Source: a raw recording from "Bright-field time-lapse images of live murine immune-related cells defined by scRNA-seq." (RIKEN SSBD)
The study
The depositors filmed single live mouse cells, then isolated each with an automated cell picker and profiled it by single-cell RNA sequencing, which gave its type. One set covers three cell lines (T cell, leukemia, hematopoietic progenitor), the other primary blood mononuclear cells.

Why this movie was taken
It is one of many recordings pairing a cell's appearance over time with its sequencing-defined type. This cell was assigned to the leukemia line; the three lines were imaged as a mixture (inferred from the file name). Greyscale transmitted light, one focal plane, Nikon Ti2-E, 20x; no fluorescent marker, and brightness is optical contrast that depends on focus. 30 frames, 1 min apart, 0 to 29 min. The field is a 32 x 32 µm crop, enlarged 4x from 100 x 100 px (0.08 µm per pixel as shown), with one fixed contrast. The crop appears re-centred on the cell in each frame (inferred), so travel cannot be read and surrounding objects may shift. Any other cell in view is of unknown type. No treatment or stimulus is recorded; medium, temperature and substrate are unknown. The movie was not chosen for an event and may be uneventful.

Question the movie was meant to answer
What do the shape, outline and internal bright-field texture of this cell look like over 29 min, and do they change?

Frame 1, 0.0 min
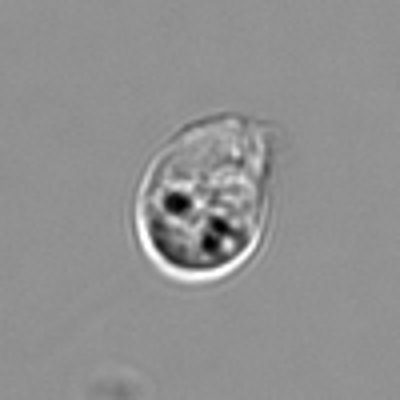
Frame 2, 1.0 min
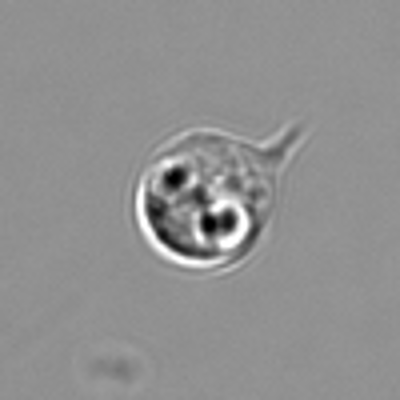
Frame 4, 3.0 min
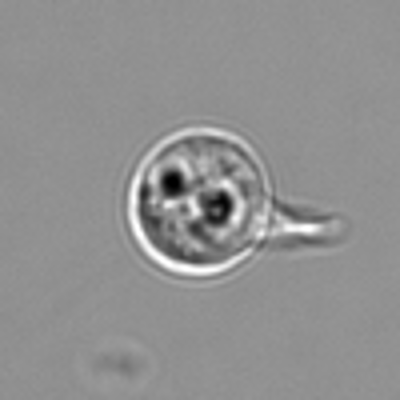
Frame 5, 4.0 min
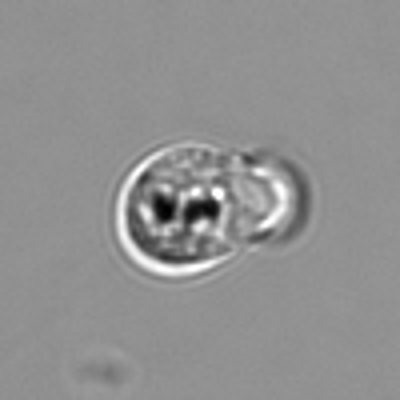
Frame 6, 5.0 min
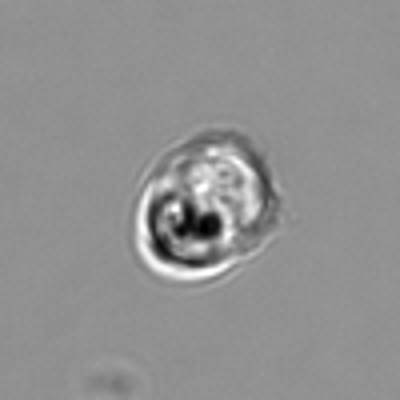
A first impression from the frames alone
Protrusion site swings back and forth within an arc centred on the rear strand's axis. Seen: protrusions point, in turn, to the side opposite the strand (frames 1-2), one side of that axis (4-5), the other side (7-9), the first side again (11-15), then back along or across the axis (16-29) and off it again at frame 30. None leaves from the strand side while the strand is visible, and the centre of the swings lies roughly opposite the strand. Known: leukocyte fronts can be steered by membrane tension, local inhibition or a fixed rear. Inference: a fixed rear may set the axis while the active site searches around it. Alternatively, flow could align both.

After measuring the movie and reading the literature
Tethered leukemia cell's front wanders opposite its tail
In one filmed mouse leukemia cell with a thin tail strand on one side, the readable fronts in 21 of 24 frames lay within 60 degrees of the opposite side, which is what an ordinary polarised white blood cell does and does not show that the strand steers it.

The test that would show whether the strand steers the front, cutting it, cannot be run here, and the nearest natural test leans against it. What is seen is a polarised leukemia cell that stays near a debris speck in the 16 frames where the speck is visible, with a thin strand at its lower-left rear.

An automated search finds that strand at 210-225 degrees in 27 of 27 frames 1-27; frame 27 is marginal against chance lines in movies without a continuous strand. Relative to the debris, the strand line is steadier than the body (detrended SD 0.33 against 0.87 um) and does not follow its sideways shifts. That fits a strand attached beyond the cell, though debris that is itself tethered is not excluded.

Fronts lie on the other side. In 21 of 24 readable frames they are within 60 degrees of opposite the strand, mean -1, SD 40 degrees. This exceeds uniform directions outside a rear sector (p = 0.001), but centring within the front half is borderline (p = 0.05). Against it, 7 of 27 raw farthest points fall on the strand side; most are blunt rear or strand stub, but frame 24 has a true blunt lobe.

"Swings back and forth" says too much. The front goes right (4-5), left (8-9), right (11-16), then stays mostly near the axis. Neighbouring frames are weakly similar (p = 0.024), side changes are as expected by chance (p = 0.27), and the cell rounds up at 6, 10 and 12. Successive new protrusions at 1-min sampling would look like this.

In frames 28-30 the old strand is at chance level and another lies at 282-303 degrees, above chance in 29 and 30 only. At frame 30 the front still points to 22 degrees, 100 off the new axis. Three frames only lean against strand control.

Elsewhere, opposition is loose. In plate1_70, 9 of 9 fronts are within 60 degrees of opposite the strand; in plate9_69, 15 of 25, and 18 of 25 relative to the rear tip (rear sector excluded, positions hand-read). In plate8_51 front and rear knob look opposite without a visible strand.

The record has no paper and is silent on this. Exploring fronts with insensitive backs are known in HL-60 cells, and anchored tails with active fronts in neutrophils. I read this as ordinary polarity with a trailing strand. Cause and mechanism are untested.

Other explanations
1. The strand sets the axis by force or membrane tension. For: strand line steady relative to debris, fronts opposite it. Against: front did not follow at frame 30; 10 of 25 plate9_69 fronts are more than 60 deg off the strand axis; opposition without a visible strand in plate8_51. Not testable without cutting. About 10%.
2. Flow aligns strand and front. For: strand angle constant for 27 frames. Against: the strand line does not move with the body's sideways shifts (r = 0.04), it kinks (frame 14) and later points elsewhere. Flow is unrecorded and the debris may itself be tethered, so not excluded. About 5%.
3. Geometry or selection: the strand marks where the rear is, and strand-side outline points were set aside. For: 7 of 27 raw tips were rear-side; p=0.05 within the front half. Against: the result exceeds uniform outside a rear sector (p=0.001). About 10%, overlapping the best explanation.

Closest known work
Nearest: PMC10553818 (opened, passages read): neutrophil-like HL-60 fronts are destabilised by local Rac inhibition, promoting exploration, while backs are insensitive. Same: wandering front, inert back. Differs: optogenetic input, migrating cells, no strand. What is left as new is only a descriptive single case with a strand and little displacement.
PMC8595366 (opened): myosin II makes a strong HL-60 rear refractory; polarised cells steer their front. Differs: channels, receptor input.
PMC2920832 (opened): Dictyostelium pseudopods split at about +/-55 deg alternating right and left. Differs: 1 s sampling, translocating amoebae; alternation is not shown here.
PMC3808352 (opened): filamin-A-null mouse neutrophils extend pseudopods normally but fail to retract the uropod; cites thin anchored tails in MLCK-inhibited cells. No front-angle measurement in the passages read.
PMC4900667 (abstract only, not opened): membrane tension as long-range inhibitor of secondary fronts.

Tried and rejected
Excess-area front vector: pulled by rear bulge and strand stub. Automatic strand finder failed in much of plate9_69, so positions were read by eye from a check. Sector-excluded tips gave picks at the sector boundary; farthest point from the rear tip (84% of 25 and 9 of 9 within 60 deg) favours opposition by construction; both replaced by local peaks. Strand-front circular correlation 0.16 and -0.06: no sign that they move together (the shift test for 0.16 gave a fraction of 0.04, not interpretable with those picks). Gain 2.5 views saturated.
Artefacts: single focal plane, 1-min sampling and out-of-focus protrusions can hide fronts and make separate protrusions look like a swing. Re-centring shifts the cell in the crop but not its angles; travel was judged only by debris. Fourfold enlargement and fixed contrast do not create a 10-um strand or protrusions.

